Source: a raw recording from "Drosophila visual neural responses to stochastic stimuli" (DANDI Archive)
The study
The authors image neurons of the motion-detection circuit in the optic lobe of living fruit flies by two-photon microscopy while the flies view visual stimuli. They alter ion channel expression in single cell types to ask how input timing affects the speed tuning of the direction-selective T4 (light edges) and T5 (dark edges) cells.

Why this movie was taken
It is one recording of many, not chosen for its content. By its label (T4T5_GC6f_Tm3) it is a genetic control, a female with the Tm3 driver and no manipulation. T4 and T5 express GCaMP6f, brighter when calcium rises; excitation 930 nm. Left: fluorescence, fixed contrast. Right: dF/F against each pixel's 25th percentile in this clip, -43.8% (black) to +635.9% (white), dim pixels damped. The clip is the first 780 of 12762 raw frames, 4 averaged per frame: 195 frames, 0 to 59.69 s, about 0.31 s apart, assuming 13 Hz (a series header says 3 Hz). Averaging blurs fast events. Stimulus identity and times are not stored; scale and orientation are unknown. Frames appear already motion-corrected, so black margins and jumps may be artefacts; bleaching is uncorrected. Horizontal stripes or uniform flicker are probably stray stimulus light.

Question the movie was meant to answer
Does fluorescence change in this control fly during the clip, and if so where, when and for how long?

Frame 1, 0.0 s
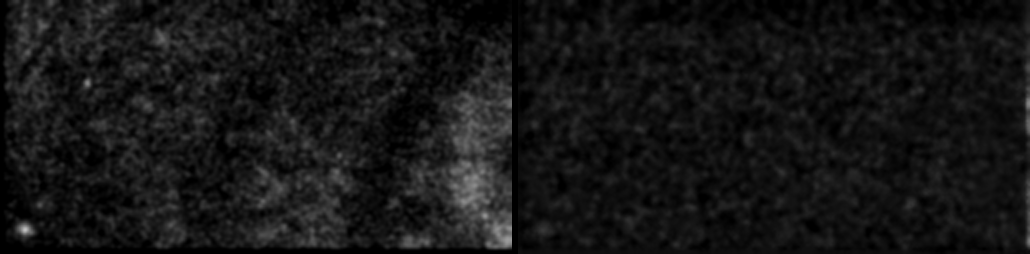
T4 and T5 neurons are the fly's first strongly direction-selective cells. T4 dendrites in the medulla compare signals from neighbouring points in visual space, carried by inputs such as Tm3, Mi1, Mi4 and Mi9, and so detect moving light edges. T5 dendrites in the lobula do the same for dark edges, using Tm1, Tm2, Tm4, Tm9 and CT1. From other work, both send axons to four lobula plate layers, one per preferred direction. Motion the preferred way depolarises the cell and opens voltage-gated calcium channels, so GCaMP6f brightens. The study alters ion channels in single cell types to shift input timing; here the Tm3 driver acts alone, so these responses should show the unmanipulated circuit.

At this moment the T4/T5 population is near its resting calcium level. GCaMP6f is dim and diffuse, as expected of densely packed fine processes, with a stronger patch beside one edge and a small bright spot in the opposite corner, perhaps a varicosity or a cell with more indicator. Neither stands out in dF/F, so they probably reflect more indicator or tissue rather than activity. The close-up holds only noise-level mottling, and the bright sliver at the dF/F margin is probably a registration artefact. Which neuropil this is remains unclear.

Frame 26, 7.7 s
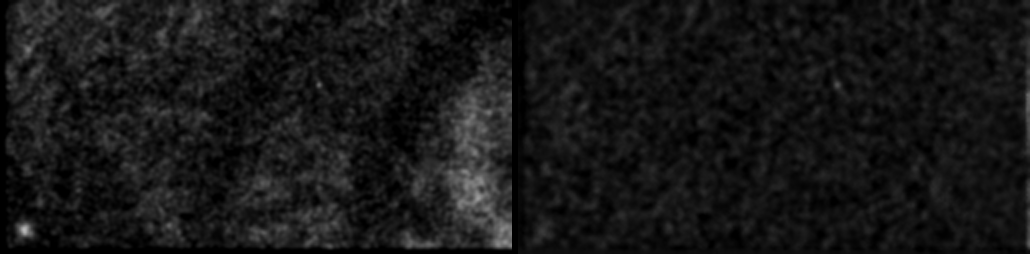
The T4/T5 population stays near resting calcium for these first eight seconds, with no sustained or spreading GCaMP6f rise. The stronger patch beside one edge and the bright spot in the opposite corner keep their places and roughly their brightness, without a lasting dF/F signal. This supports the earlier reading that they reflect indicator density or tissue rather than a calcium transient, though steady calcium would look the same. A pinpoint brightening mid-field at 7.7 s is too small and isolated to call a response.

Such quiet suits direction-selective neurons. In other work, T4 and T5 respond weakly to static scenes, and in T4, glutamate released by Mi9 in the dark opens chloride channels that hold the cell back until a light edge arrives. Probably no effective motion is reaching these cells, but without stimulus times, non-preferred motion or a view outside their receptive fields is also possible. Weak responses could be lost in the noise and wide dF/F scale.

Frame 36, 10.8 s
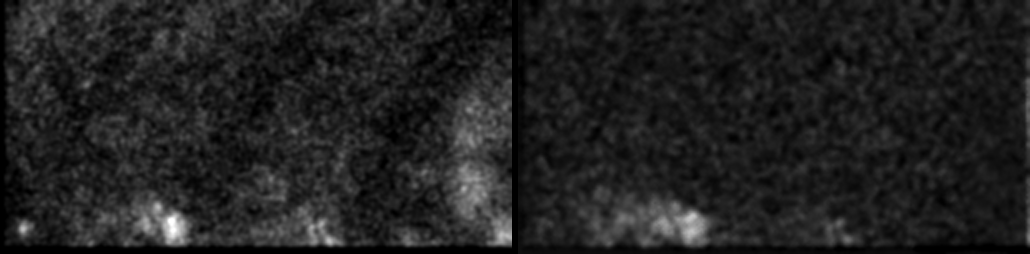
Small groups of T4/T5 processes now raise calcium one after another, ending the quiet start. Streak-like processes in the corner farthest from the steady patch brighten at 8.0 s, peak near 8.6 s and have mostly faded by 10.2 s. A weaker, broader group in the half nearer the steady patch rises meanwhile, peaking at 9.2 s, and one thin, curved interior process follows at 9.8 s. By 10.8 s a larger, clumped group along the edge beside the bright spot gives the strongest dF/F so far, having been dark at 10.5 s.

From about 8 s the tissue without responding cells also brightens, slowly and evenly. That is better explained by stray light from a brightening display than by calcium, so a visual stimulus probably began as the corner cells responded. Each T4 or T5 cell sees only a small part of visual space, and neighbours map neighbouring points, so separate, short-lived clusters probably reflect local motion reaching different cells, or cells tuned to different directions. The sites jump rather than sweep smoothly, and a mixture of neuropils is possible.

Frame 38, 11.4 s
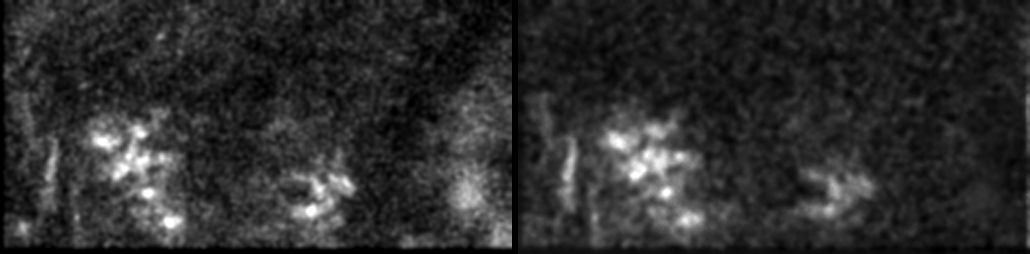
Calcium activity now travels through the T4/T5 population instead of flashing in place. The edge cluster peaks at 11.1 s and has partly faded by 11.4 s, while bead-like sites deeper in the field brighten. A second, smaller cluster farther along the same edge, already faint at 10.8 s, also shifts inward. Near the bright spot, thin processes light up in turn, each successive one farther from the main cluster.

The earlier note that sites jump does not hold for these two clusters. Their parallel advance fits a moving edge, or another moving pattern, exciting neighbouring cells in sequence across a retinotopic map. Two clusters could be two map copies, in different layers or neuropils, or two features in the scene. The beads are probably axon terminals or dendritic branches, and the thin processes connecting neurites. The patch and bright spot hold position without comparable dF/F, making tissue movement a poor explanation. Stimulus direction remains unknown.

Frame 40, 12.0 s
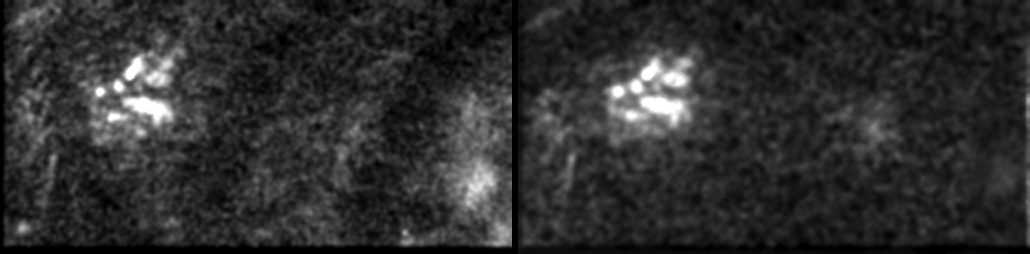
The travelling T4/T5 response concentrates in the main cluster and weakens in the second. Terminals nearest the edge, active at 11.4 s, have faded almost completely by 12.0 s, while sites deeper in the field brighten into a compact group of large beads. Most sites stay bright for only about 0.3 to 0.9 s, so each cell's calcium probably rises and is cleared as the stimulus crosses its small receptive field; GCaMP6f decay and frame averaging lengthen this. The bulbous, separate beads favour axon terminals over fine dendrites.

The second cluster shifts inward too, but leaves only a faint haze by 12.0 s. The two groups therefore probably differ in tuning or in the visual region sampled, or the second partly leaves the imaging plane. At 11.7 s another thin process lights up farther along the direction of advance, with a faint strand leading toward the main cluster, then fades, consistent with neurites active in the same sweep. The steady patch is not silent: its GCaMP6f signal rises by roughly 40% by 12.0 s, small on this dF/F scale, so it probably contains weakly driven cells too.

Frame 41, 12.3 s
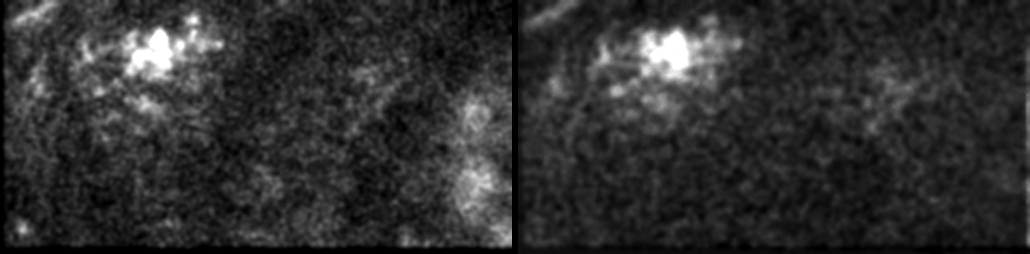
The calcium wave moves on to the next set of T4/T5 cells. Most of the large beads active at 12.0 s have dropped to faint remnants, while terminals just ahead of them, in the same direction of advance, brighten into one compact mass. One old bead dims in place, so activity is being handed from cell to cell rather than tissue shifting. Each site's brief signal probably reflects calcium channel opening as the stimulus crosses its receptive field, then closure and clearance.

The thin processes alongside keep step: the one lit at 12.0 s fades, others farther along brighten, and a streak appears in the corner where activity began at 8.0 s. A faint strand again reaches toward the main cluster, so these are probably neurites of the same population, though continuity is unproven. The second cluster persists as a weak haze that also advances, so it may sample the same motion with weaker drive or partly out of plane.

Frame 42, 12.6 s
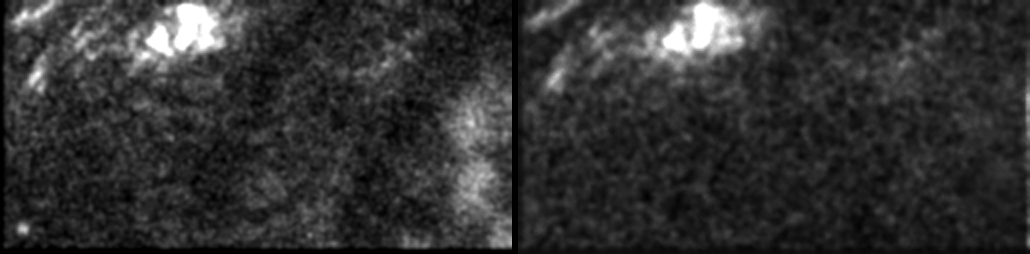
The calcium wave reaches the far side of the imaged T4/T5 population, about 1.8 s after appearing at the opposite edge. The lower part of the compact mass active at 12.3 s goes dark, while terminals ahead of it brighten as two large bodies separated by a dark gap. The weaker sites trailing behind fall to near background, so the active group is tighter. This probably reflects strongly driven neighbouring cells with tightly packed terminals, followed by quick calcium clearance behind the moving feature. Both bodies saturate the display, so their peak calcium cannot be compared.

The thin processes do not simply pass the signal along: the corner streak stays bright from 12.3 to 12.6 s, and another just behind it brightens. They lie near where activity flickered at 8.3 s, so some may be responding again. The second cluster's haze advances in parallel but remains weak, supporting shared motion with weaker drive or partial sampling. Whether the main wave ends or leaves the field cannot yet be judged.

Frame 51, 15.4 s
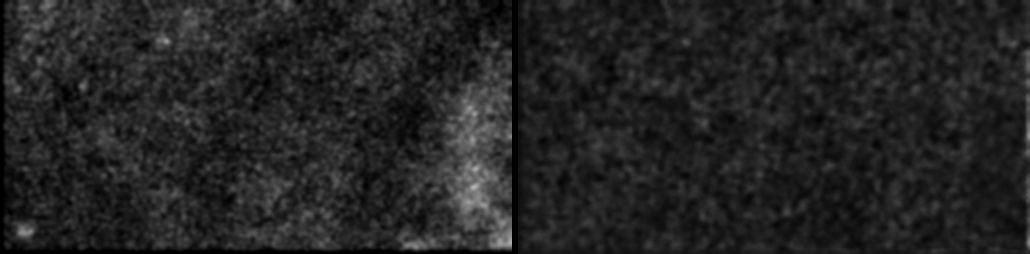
The T4/T5 population completes its response and returns to rest. At 12.9 s the calcium wave has moved on to the field border: one of the two bright bodies has dimmed in place, and the other is cut off by the border. The main group therefore probably continues into cells outside the view, though a stimulus ending at about this time would look similar. The thin processes alongside peak together as longer streaks at 12.9 s, closer to shared activation than to the earlier one-by-one sequence.

By 13.5 s only a weak residue remains in both groups, and by 14.2 s no local response is left. Such a quick fall is expected once motion drive stops, calcium channels close, and pumps and buffers clear calcium, with GCaMP6f unbinding adding a short tail. A raised background stays behind, equal in dim and bright tissue, so it is probably stray light from a display that is now brighter rather than lasting calcium. The sweep accompanied that brightening, so the moving feature was probably a light edge, which in other work drives T4 rather than T5 (PMC5582866). The main sweep lasted about 2 s in view.

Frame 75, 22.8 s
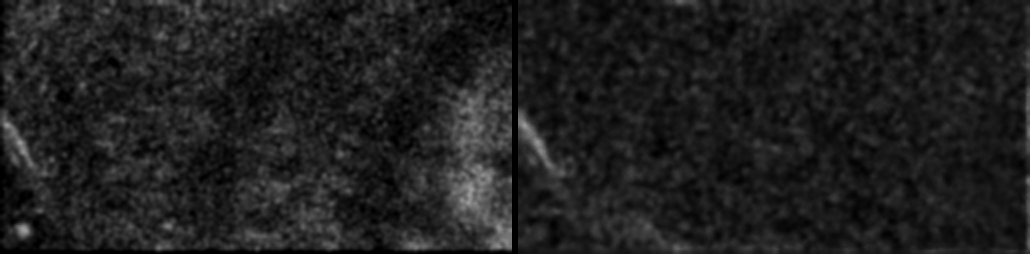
The T4/T5 population rests for about seven seconds after the sweep, then a small group of its processes raises calcium again. From 15.4 to 22.5 s, dF/F shows no local response in any frame, so there is no after-response. By 22.8 s a thin, slightly curved process has lit up along the edge between the bright spot and the corner where activity first flickered. It was at background at 22.5 s. It now stands out in raw fluorescence too, with a faint second strand beside it and weak haze along the edge near the bright spot.

The steady patch and bright spot barely change, so a calcium rise in a neurite is more likely than tissue shift. Before it, from about 20 s, the even background that had stayed high since the first sweep begins to sink, probably because the display is darkening. The process may therefore open a response to a dark moving feature, which would point to T5 (PMC5582866), although spontaneous activity in one neurite cannot be excluded.

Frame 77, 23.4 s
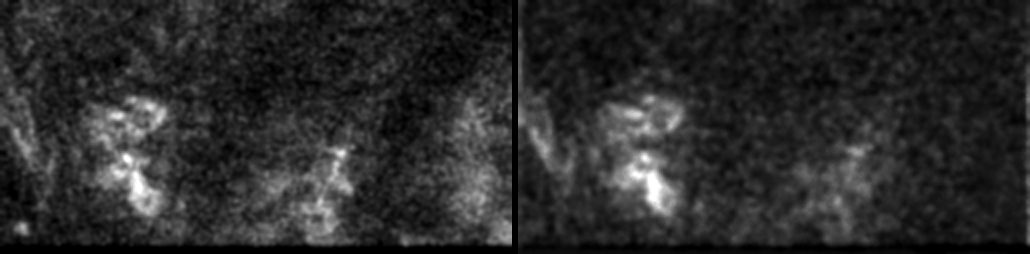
A second, larger T4/T5 response is under way, so the process that lit up at 22.8 s was its first visible sign. That process peaks at 23.1 s and is dimmer by 23.4 s, with a parallel strand now visible, just as the main terminal group strengthens from faint haze to strong dF/F. The bright spot holds its place, so tissue shift is a poor explanation.

The order differs in part from the first sweep. Then, activity was strongest at the edge before moving inward, with thin processes peaking late. Now two sets of main-group terminals, at different depths and separated by a dark gap, are already active together after the thin process, and the terminals right at the edge respond little. The centre of activity still shifts inward from 23.1 to 23.4 s in both groups, so the direction is probably the same, with a wider active zone.

The second group rises too, with its brightest site changing from 23.1 to 23.4 s, which supports shared drive. Its raw signal rises clearly but its dF/F stays modest, so higher resting fluorescence, not only weaker drive, may make it look faint.

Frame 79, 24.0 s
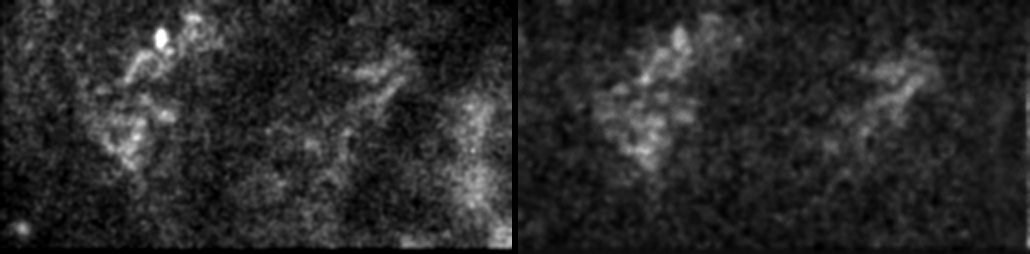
The second T4/T5 response sweeps in the same direction as the first and through largely the same main-group territory. The brightest terminals nearest the entry edge dim at 23.7 s as cells in the former dark gap brighten. By 24.0 s the deepest of those first terminals are nearly dark, and a strand and an intense bead are lit near the far border.

The second group advances in parallel, its activity shifting from terminals near the entry edge to elongated processes on the far side, where its dF/F comes closer to the main group's than in the first sweep. This strengthens the case for shared visual drive. The steady patch also brightens briefly, by about a third, at 24.0 s.

The active zone is wider than before. A broader stimulus, or slower and less synchronous responses, would explain it, with new cells recruited before calcium clears behind. If this is a dark edge, T5 terminals would be responding where T4 terminals did in the first sweep, as expected because T4 and T5 cells of one preferred direction share a lobula plate layer (PMC5582866). The thin process that responded first is almost back to background, while the bright spot stays put, against tissue movement.

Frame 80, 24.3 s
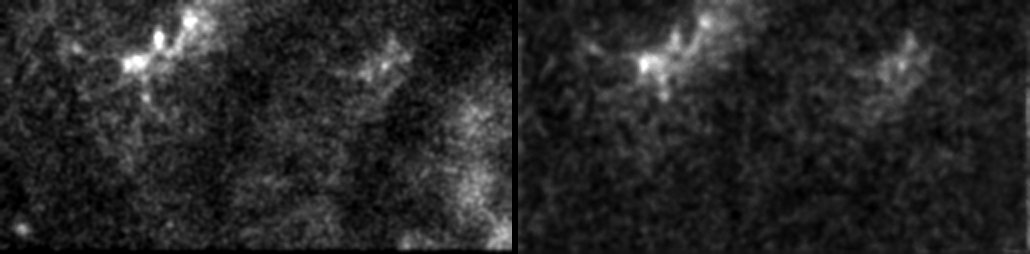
The second T4/T5 sweep now gathers at the far side of the main group, and the cells behind it return toward rest. The broad field of mid-depth terminals still active at 24.0 s falls to about a third of its dF/F within one frame, so their calcium clears almost as fast as GCaMP6f can report it. The active zone in the main group, unusually wide until now, has narrowed. Ahead of it, a compact terminal mass beside the old strand becomes the brightest site, and a bead nearer the border strengthens, joined by a strand that may be its neurite. The bead that was brightest at 24.0 s dims in place between them, so drive is passing among cells rather than tissue moving.

The second group keeps step: its elongated processes contract to a small cluster toward the same border, which is as bright as before. Both groups advancing and narrowing together again favours shared visual drive. Whether the stimulus is ending or moving to cells outside the view remains open.

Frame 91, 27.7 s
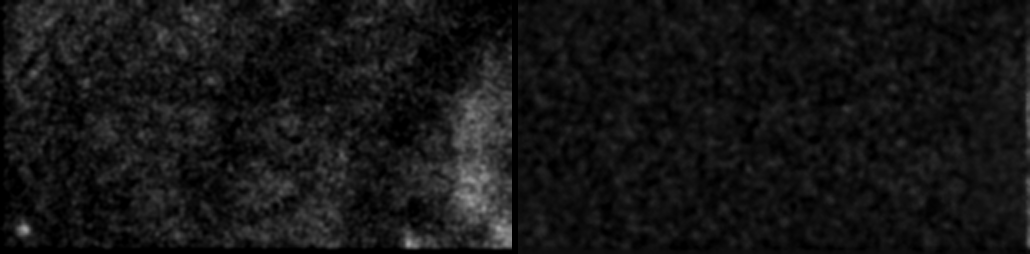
The second T4/T5 sweep leaves the imaged population, and the cells return to rest. By 24.9 s the terminal mass that dominated at 24.3 s has fallen to a faint remnant, while a row of beads at the border is bright. This favours motion passing to cells outside the view over a stimulus stopping in place. The second group is already near background, and only weak haze remains by 25.5 s. Rest then holds to 27.7 s, so calcium channels have probably closed and pumps and buffers restored resting calcium. The patch and bright spot persist without clear dF/F.

Counting from the first edge haze at 22.8 s, this crossing lasts about 2 s, like the first, and comes 12 s after it. Over the same seconds the even background falls back to its level before the first sweep. If that background is stray display light, the first sweep brightened the screen and this one darkened it, so a light edge and then a dark edge probably crossed in the same direction, driving first T4 and then T5 cells. Such pairing makes visual drive far likelier than spontaneous activity.

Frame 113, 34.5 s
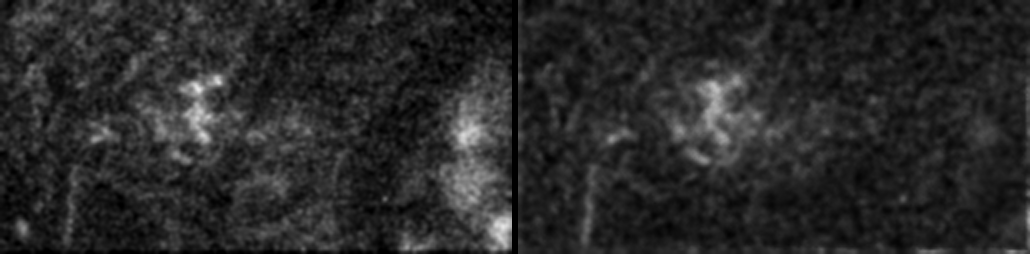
The T4/T5 population rests until about 32 s, then begins a third response that runs the opposite way. Thin processes light up in the corner from 32.0 s. At 33.2 s cells at the former exit border join them, and over the next four frames the active group moves steadily inward, cell group by cell group, until by 34.5 s that border is almost dark, a branched group is active deeper in the field and a thin process near the bright spot has lit up.

This reversal probably means motion in the opposite direction, exciting cells with the opposite preference. The wave does not retrace the earlier path: it runs in a parallel band beside it, on the side facing the second group, with at most a quarter of its area shared. Separate bands for opposite directions favour axon terminals in neighbouring lobula plate layers, where T4 and T5 cells sort by preferred direction (PMC5582866). A weaker companion band again lights up beside it, strongest at the border. The even background rises once more, so this is probably a light edge acting on T4.

The steady patch gains about 40% from 33.8 s, a brief weak response like that in the earlier sweeps; the bright spot begins to dim, so slight focus drift may also be starting.

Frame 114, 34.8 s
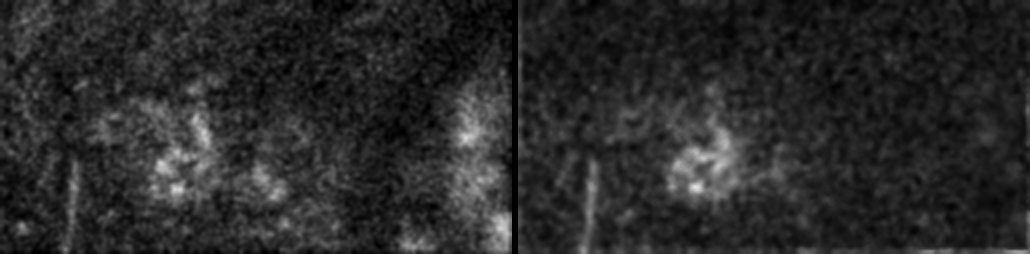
The third T4/T5 response continues as a wave travelling back toward the edge where the first two sweeps entered. The upper arms of the branched group lose calcium in place, its lower segment stays lit, and processes dark 0.3 s ago brighten beyond it into a connected, beaded ring. Because the lower segment keeps its position while its neighbours swap activity, cells are being recruited in turn rather than tissue sliding.

A second, weaker set of cells beside it takes part: its raw GCaMP6f signal rises on the side nearest the same edge, though dF/F stays weak, again consistent with shared drive and a higher baseline. It lies between the new main band and the second group of the first sweeps, so the weaker response also seems to have its own band for this direction. The thin process near the bright spot strengthens with a faint strand beside it. Motion in the opposite direction is the likeliest cause, driving cells with the opposite preference. The steady patch is still brighter than at rest but has passed its peak, so it responds briefly with the wave rather than staying active.

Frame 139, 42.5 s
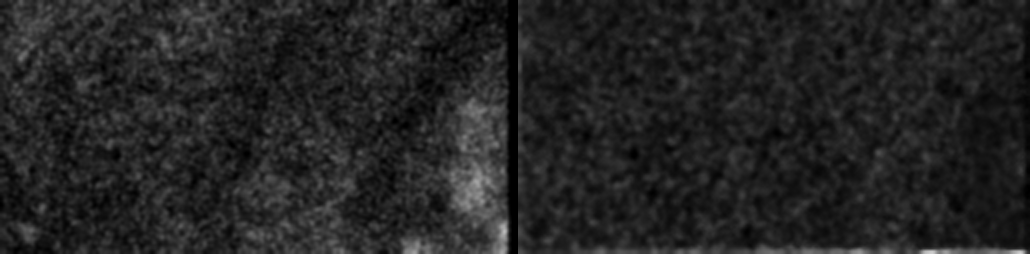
The T4/T5 population carries its third response through to the entry edge of the first two sweeps and returns to rest, apart from one local event. From 35.1 to 35.7 s the active group moves on to that edge and fades there, so the reversed wave crossed the whole field in about 2.5 s. By 36.0 s the main cells, the thin process near the bright spot and the weaker companion band are all quiet, their calcium cleared.

At 36.3 s a few streak-like processes brighten at the border where the first two sweeps left, near the corner that first flickered. They peak at 36.9 s and are almost gone by 38.8 s. At 8 s these cells led the edge group; now, with motion reversed, they follow it. That order fits receptive fields lying beyond those of the edge cells along the same motion path, so they are probably driven late by the same feature rather than spontaneously.

Rest then holds to 42.5 s under a steadily high background, probably a display left bright by a light edge. The bright spot has lost about half its signal since 34 s without moving sideways, so a small, lasting focus change is likely.

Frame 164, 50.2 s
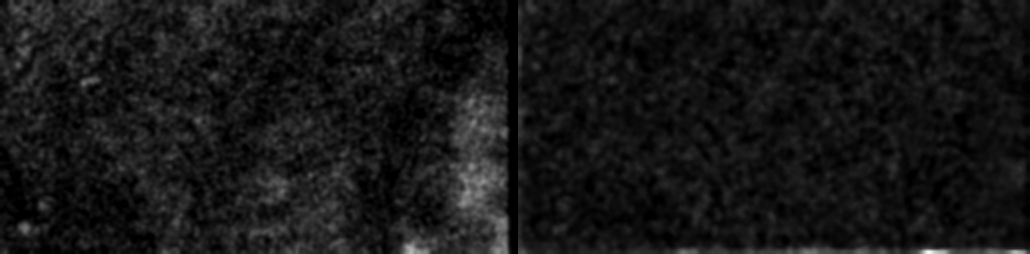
The T4/T5 population responds a fourth time, in the reversed direction, then returns to rest. It is quiet at 45.2 s. At 45.5 s haze appears at the border where the first two sweeps left, and by 46.5 s a branched group and two large bright sites deeper in the field have strongly raised calcium. The activity then moves on in steps, fading behind, and reaches the far side as weak haze by 47.4 s, a crossing of about 2 s. The companion band beside it travels in parallel, brighter relative to the main group than in any earlier sweep. Thin processes join in turn, ending with one near the far side at 47.7 s, where a slight frame shift may alter its brightness.

The path matches the third response and lies beside that of the first two, so the same opposite-preferring cells are probably involved. The even background falls from about 44 s to 50 s, probably because the display darkens, so this is likely a dark edge acting on T5, as the third was a light edge acting on T4. The darker dF/F background is therefore loss of stray light, not calcium falling below rest. Only a small site at the former exit border is faintly active at 48.9 s, and it is gone by 50.2 s.

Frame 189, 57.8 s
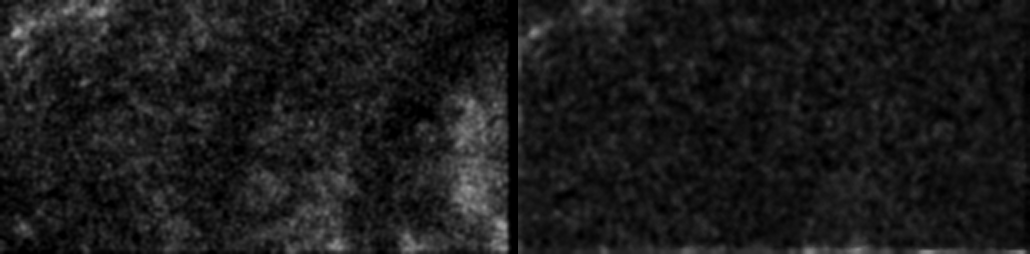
The T4/T5 population rests from 50.2 to 56.0 s, then a few processes respond weakly. By 56.3 s, streak-like processes have raised GCaMP6f signal along the former exit border, and by 56.6 s in the adjoining corner that first flickered. At 57.8 s some of these have dimmed while others nearer the corner and border are lit, so different neurites are probably active in turn, although dF/F stays far below the earlier sweeps. The second group rises faintly at the same time, peaking near 56.9 s.

This repeats the opening pattern at 8-10 s, when the same border and corner brightened with a faint second-group rise, about 48 s earlier. The even background also starts to climb again from 56 s, probably as the display brightens. A light stimulus has therefore probably begun and is reaching only the few cells whose receptive fields it crosses first, more likely than spontaneous activity. No wave has yet reached the main group. The bright spot is dim but steady, as it has been since the middle of the clip.

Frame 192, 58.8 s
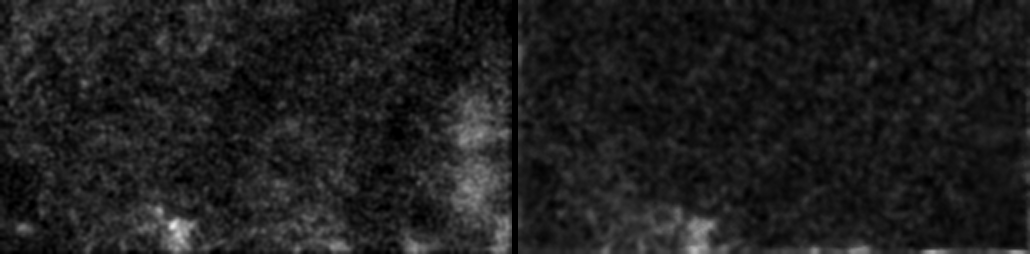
The T4/T5 population begins a stronger response at the entry edge of the first two sweeps, as the weak corner activity ends. The streak-like processes in the corner fade stepwise and are near background by 58.5 s. By 58.8 s a compact group of processes along the edge beside the bright spot has abruptly raised calcium, in raw GCaMP6f signal and dF/F, with weaker haze reaching toward the bright spot. That spot and the steady patch stay put, so tissue sliding into view is unlikely.

No activity crosses the quiet cells between corner and edge, so this is probably separate local drive rather than a reversed wave arriving. The order, corner flicker and then edge cluster about 2.5 s later, matches the start of the first sweep, and here too the even background is climbing, probably with display light. A fifth response, to a light edge moving in the original direction, is therefore likely, but inward travel is not yet seen. The second group is back near rest after its faint early rise.

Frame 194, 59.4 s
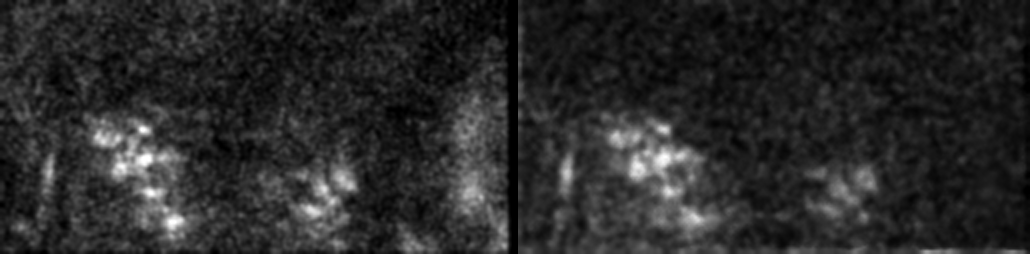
The T4/T5 population turns its edge activity into a fifth travelling response, in the direction of the first two sweeps, supplying the inward travel missing at 58.8 s. The edge cluster peaks at 59.1 s, then dims in place by 59.4 s as a chain of bead-like sites deeper in the field, at most hazy before, raises calcium. Because the old site keeps its position while others brighten, successive cells are probably being recruited as motion crosses their receptive fields.

The second group joins at 59.1 s and advances in parallel, again with clear raw signal but modest dF/F, which supports shared drive. A thin process near the bright spot also lights up at 59.4 s.

Edge peak followed by deeper beads matches 11.1 to 11.4 s, about 48 s earlier, or four roughly 12 s cycles. This strengthens repeated visual stimulation, probably with direction varying between presentations. Whether this sweep reaches the far border is not yet seen.

